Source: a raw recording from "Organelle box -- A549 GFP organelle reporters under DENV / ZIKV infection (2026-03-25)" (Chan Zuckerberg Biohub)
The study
Live A549 human lung adenocarcinoma cells, each well carrying one GFP-tagged organelle marker (NPM1, H2BC21, ACTB, SLC3A2 or G3BP1), were imaged in 3D every 6 h on a spinning-disk confocal. There were four conditions: two uninfected wells, one Dengue-infected well and one Zika-infected well per marker.

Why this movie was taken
It is one of 9 fields from the Zika-infected H2BC21 well (D2), part of a systematic collection and not chosen for an event. Comparison fields come from Dengue well C2 and uninfected wells A2 and B2. Left: GFP-H2BC21, a chromatin marker, as a maximum projection that may not span the whole cell depth, gamma 0.7, fixed contrast; the brightest parts can saturate. Right: label-free phase, one plane, reconstructed from brightfield. Scale 0.353 µm per pixel. Three frames, 0, 6 and 12 h after the first; filming began a few hours after virus was added, dose not given. Later frames had no cells in focus and were cut. No channel reports which cells are infected. Cells can move, divide or detach unseen between frames. Bleaching, drift and focus are uncorrected. Fields may overlap and are not independent replicates.

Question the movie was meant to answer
In a well given Zika virus, do nuclear chromatin, cell shape or cell number change over 12 h, and if so how?

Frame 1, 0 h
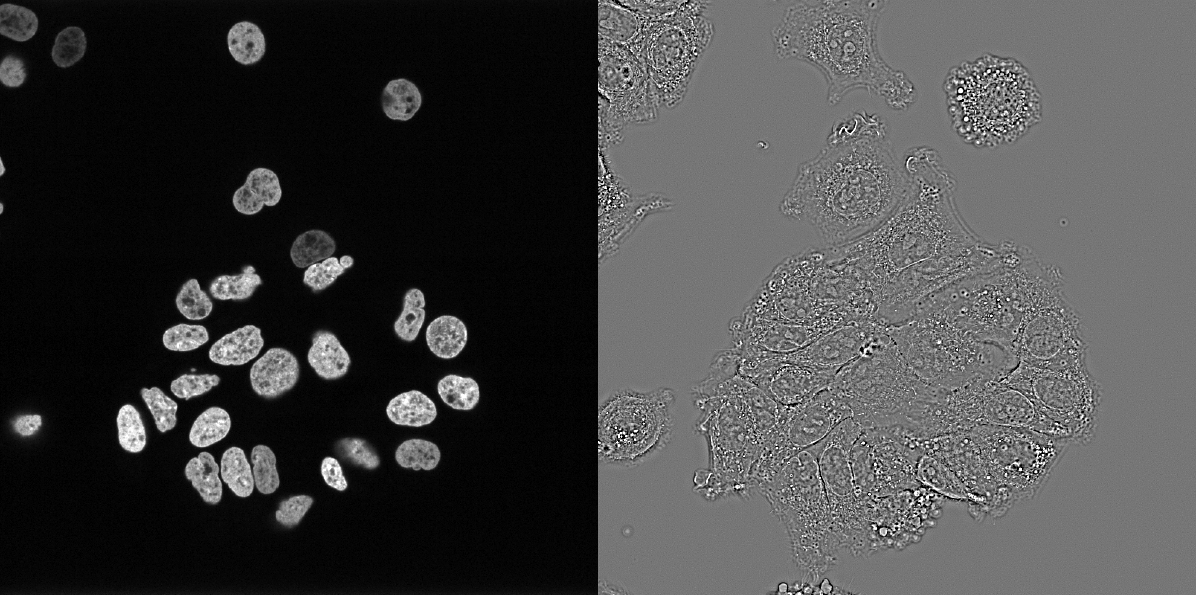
A549 cells are lung carcinoma cells that keep epithelial adhesion, and here most have gathered into one cohesive island, with a few spread or rounded cells outside it. GFP-H2BC21 is a core histone built into nucleosomes, so it reports how DNA is packed, and its signal should condense into chromosomes at mitosis or into dense fragments in apoptosis.

Zika virus is an RNA virus that replicates on ER membranes in the cytoplasm. Its NS5 protein can enter nuclei (PMC6953166), but most effects on chromatin would probably be indirect, through stress, interferon signalling, cell-cycle change or death. The experiment asks whether such effects appear over 12 h.

For now nearly all cells are in interphase: their chromatin is mottled, with dark holes where nucleoli exclude it, and I see no clear mitotic figures. Several island nuclei are lobed or carry a bleb or micronucleus-like body, and one cell outside has a bilobed nucleus. Uninfected fields at the same time hold similarly many indented nuclei, so these cannot be credited to virus; chromosomal instability in this cancer line could explain them. The rounded, granular single cell keeps an interphase-like nucleus, so it is not in mitosis. It may be poorly attached, and an uninfected well has cells like it. A vesicle-filled patch lies at the island's lower edge; its cause is not shown. Which cells are infected is unknown.

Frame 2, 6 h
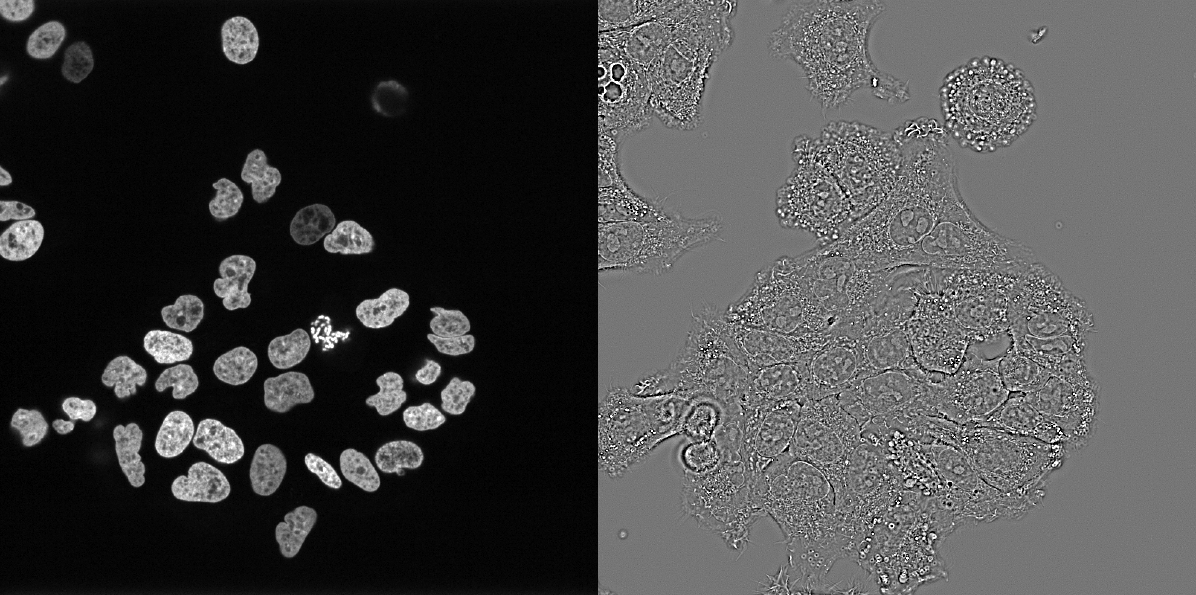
The cells are dividing at several places. One island cell has entered mitosis, its chromatin packed into separate, very bright short rods with no metaphase plate, as in prometaphase; apoptotic fragmentation usually leaves smooth round balls instead. At the island's left margin two rounded cells touch, each with only a faint H2B glow, so their chromatin probably lies above the imaged depth. They look like sisters finishing division: a large, bright nucleus that lay there has gone, and uninfected wells show such pairs around separated chromosomes.

On the right margin three large, smooth nuclei of about 180–205 µm² have given way to about six smaller ones, including two pressed flat face to face, so three cells there probably divided unseen. Divisions like these account for most of the rise in nuclei; some cells also entered at the edges. The isolated cell beside the island has spread and made contact with it, and the extended cell now holds two nuclei and a micronucleus-like body.

The outlying bilobed nucleus has become two nuclei with a border between their cells; either that cell divided unseen, or these were two touching nuclei.

Deeply notched or kidney-shaped nuclei include several of the probable new daughters, whose nuclei may still be reshaping. Zika can enclose its replication sites and the nucleus in a microtubule cage (PMC13288479), but notched nuclei are hardly commoner overall than at 0 h and as common in uninfected wells. The detached rounded cell persists without dense fragments; its nucleus is now a dim ring, perhaps leaving the imaged depth. There is no widespread chromatin collapse or cell loss.

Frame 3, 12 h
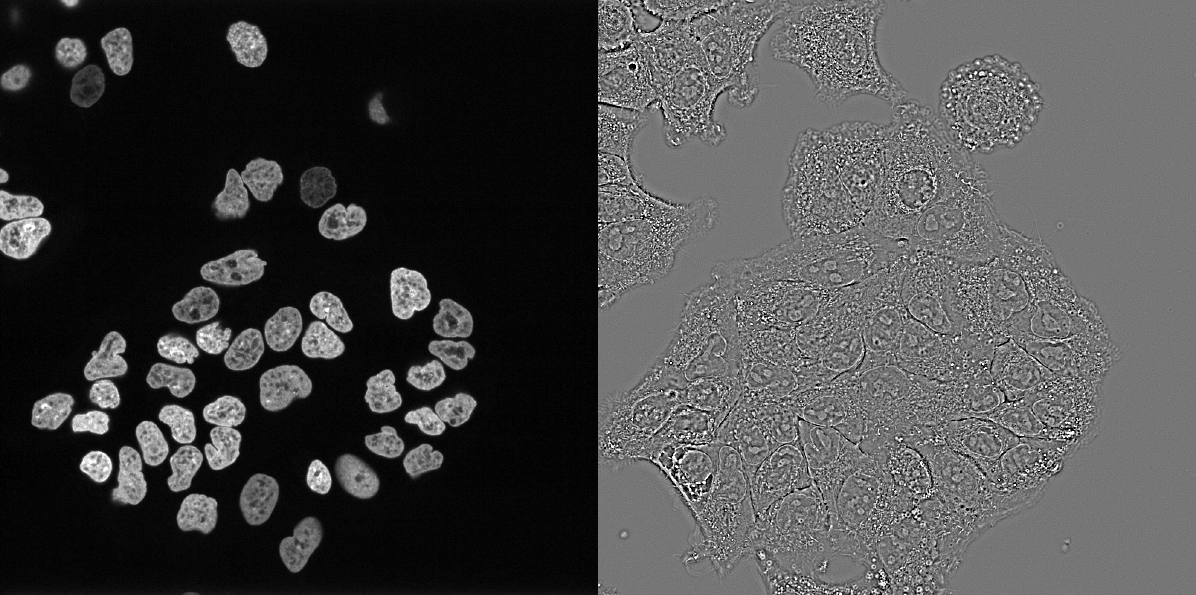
The cells kept dividing. The prometaphase cell's chromosomes are gone, and two adjacent interphase nuclei of matching brightness lie in its place, so it probably completed mitosis and its chromatin decondensed. Three large, bright nuclei in the lower left of the island appear to have given way to about six smaller ones, mean area falling from about 230 to 165 µm², and another bright nucleus above them to a notched pair. Their size and brightness at 6 h fit late S or G2 cells, though the divisions themselves went unseen. At the lower right, a nucleus marked by a small bleb has been replaced by two smaller notched nuclei, another probable division. Visible nuclei rise from roughly 40 to 50, helped slightly by cells arriving at the edges.

The two rounded sister cells at the left margin have flattened, and compact, bright nuclei now lie in focus there, as expected of daughters re-entering interphase; one still sits in a contracted cell full of vesicles. The island has also closed its internal gap.

In the upper part of the island, the cell with the dimmest nucleus has changed: that nucleus is smaller and rounder, its large nucleoli no longer stand out, and a dense rim of granules surrounds it. This could be stress, organelle clustering or a shift in focus, and nothing here ties it to virus.

Notched nuclei persist, many of them in probable daughter pairs. The detached rounded cell shows only a dim chromatin wedge, either shrinkage or a partial view. Growth and nuclear shape stay within the range of uninfected fields over the same 12 h, so there is no clear Zika effect, but infected cells could be present.

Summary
A549 cells in an epithelial-like island kept adhering, moving and dividing throughout the movie. GFP-H2BC21, part of the nucleosome, let their chromatin be followed through that cycle. At 0 h the chromatin was interphase-like, mottled around nucleoli that exclude it, and some nuclei were already lobed. By 6 h one cell had condensed its DNA into separate chromosomes, a rounded pair at the left margin was probably finishing division, and three large nuclei on the right had given way to about six smaller ones. The outlying cell with a bilobed nucleus had become two bordered cells, and a neighbour had joined the island. By 12 h two interphase nuclei lay where the chromosomes had been, probably its daughters, the rounded pair had flattened, about five more large nuclei had apparently been replaced by pairs, and the cells had closed the island's internal gap. Visible nuclei rose from about 32 to 41 to 49, mostly through division, with some arrivals. Zika replicates in the cytoplasm, so nuclear effects would probably be mainly indirect; I saw no widespread pyknosis, fragmentation or cell loss.

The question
The movie answers partly. It shows change, but none that sets it apart from uninfected cells. Cell number rose by roughly half over 12 h; by one automatic count nuclei rose 1.6-fold here, 1.4-fold in two other Zika fields and 1.4- to 1.7-fold in three uninfected ones. Chromatin condensed in one cell at 6 h and was decondensed in its probable daughters at 12 h; uninfected fields hold mitotic figures too. Clearly indented nuclei were about 21, 24 and 26% of the total at 0, 6 and 12 h, no convincing increase, against 16–44% in uninfected fields. Cells rearranged, spread and packed together without general rounding. The timing may simply be early: in other work, A549 monolayers given one infectious unit per cell began losing impedance, as cells rounded, about 24 h after infection (PMC9431523). With no infection marker or dose, infection could be sparse, or its effects later or subtler.

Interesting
1. Nuclear lobing on the island's right side appeared where large, smooth nuclei had been replaced by pairs of small ones, so it probably reflects recent mitotic exit and crowding more than virus. Confidence is moderate, because the divisions went unseen. Measure nuclear solidity against time since division in all wells, with lamin, tubulin and Zika envelope staining.

2. The detached round cell persisted for 12 h while its H2B signal shrank from a disc to a dim ring and then a wedge, although phase still shows internal concentric structure. Its nucleus may have left the imaged depth, or its chromatin may be deteriorating. An uninfected well has similar granular round cells, so this is no sign of infection in itself. Confidence in either reading is low. Full z-stacks and a viability dye would separate them.

3. At 12 h two cells look unlike their neighbours. One left-margin cell, probably a daughter of the rounded pair, remains contracted and vesicle-filled around a compact, bright nucleus. In the upper island, the cell with the dimmest nucleus has gained a dense granular rim around it. Either could be slow respreading, stress or early infection. Confidence is low. Shorter intervals with caspase, ER and viral-antigen labels would test this.

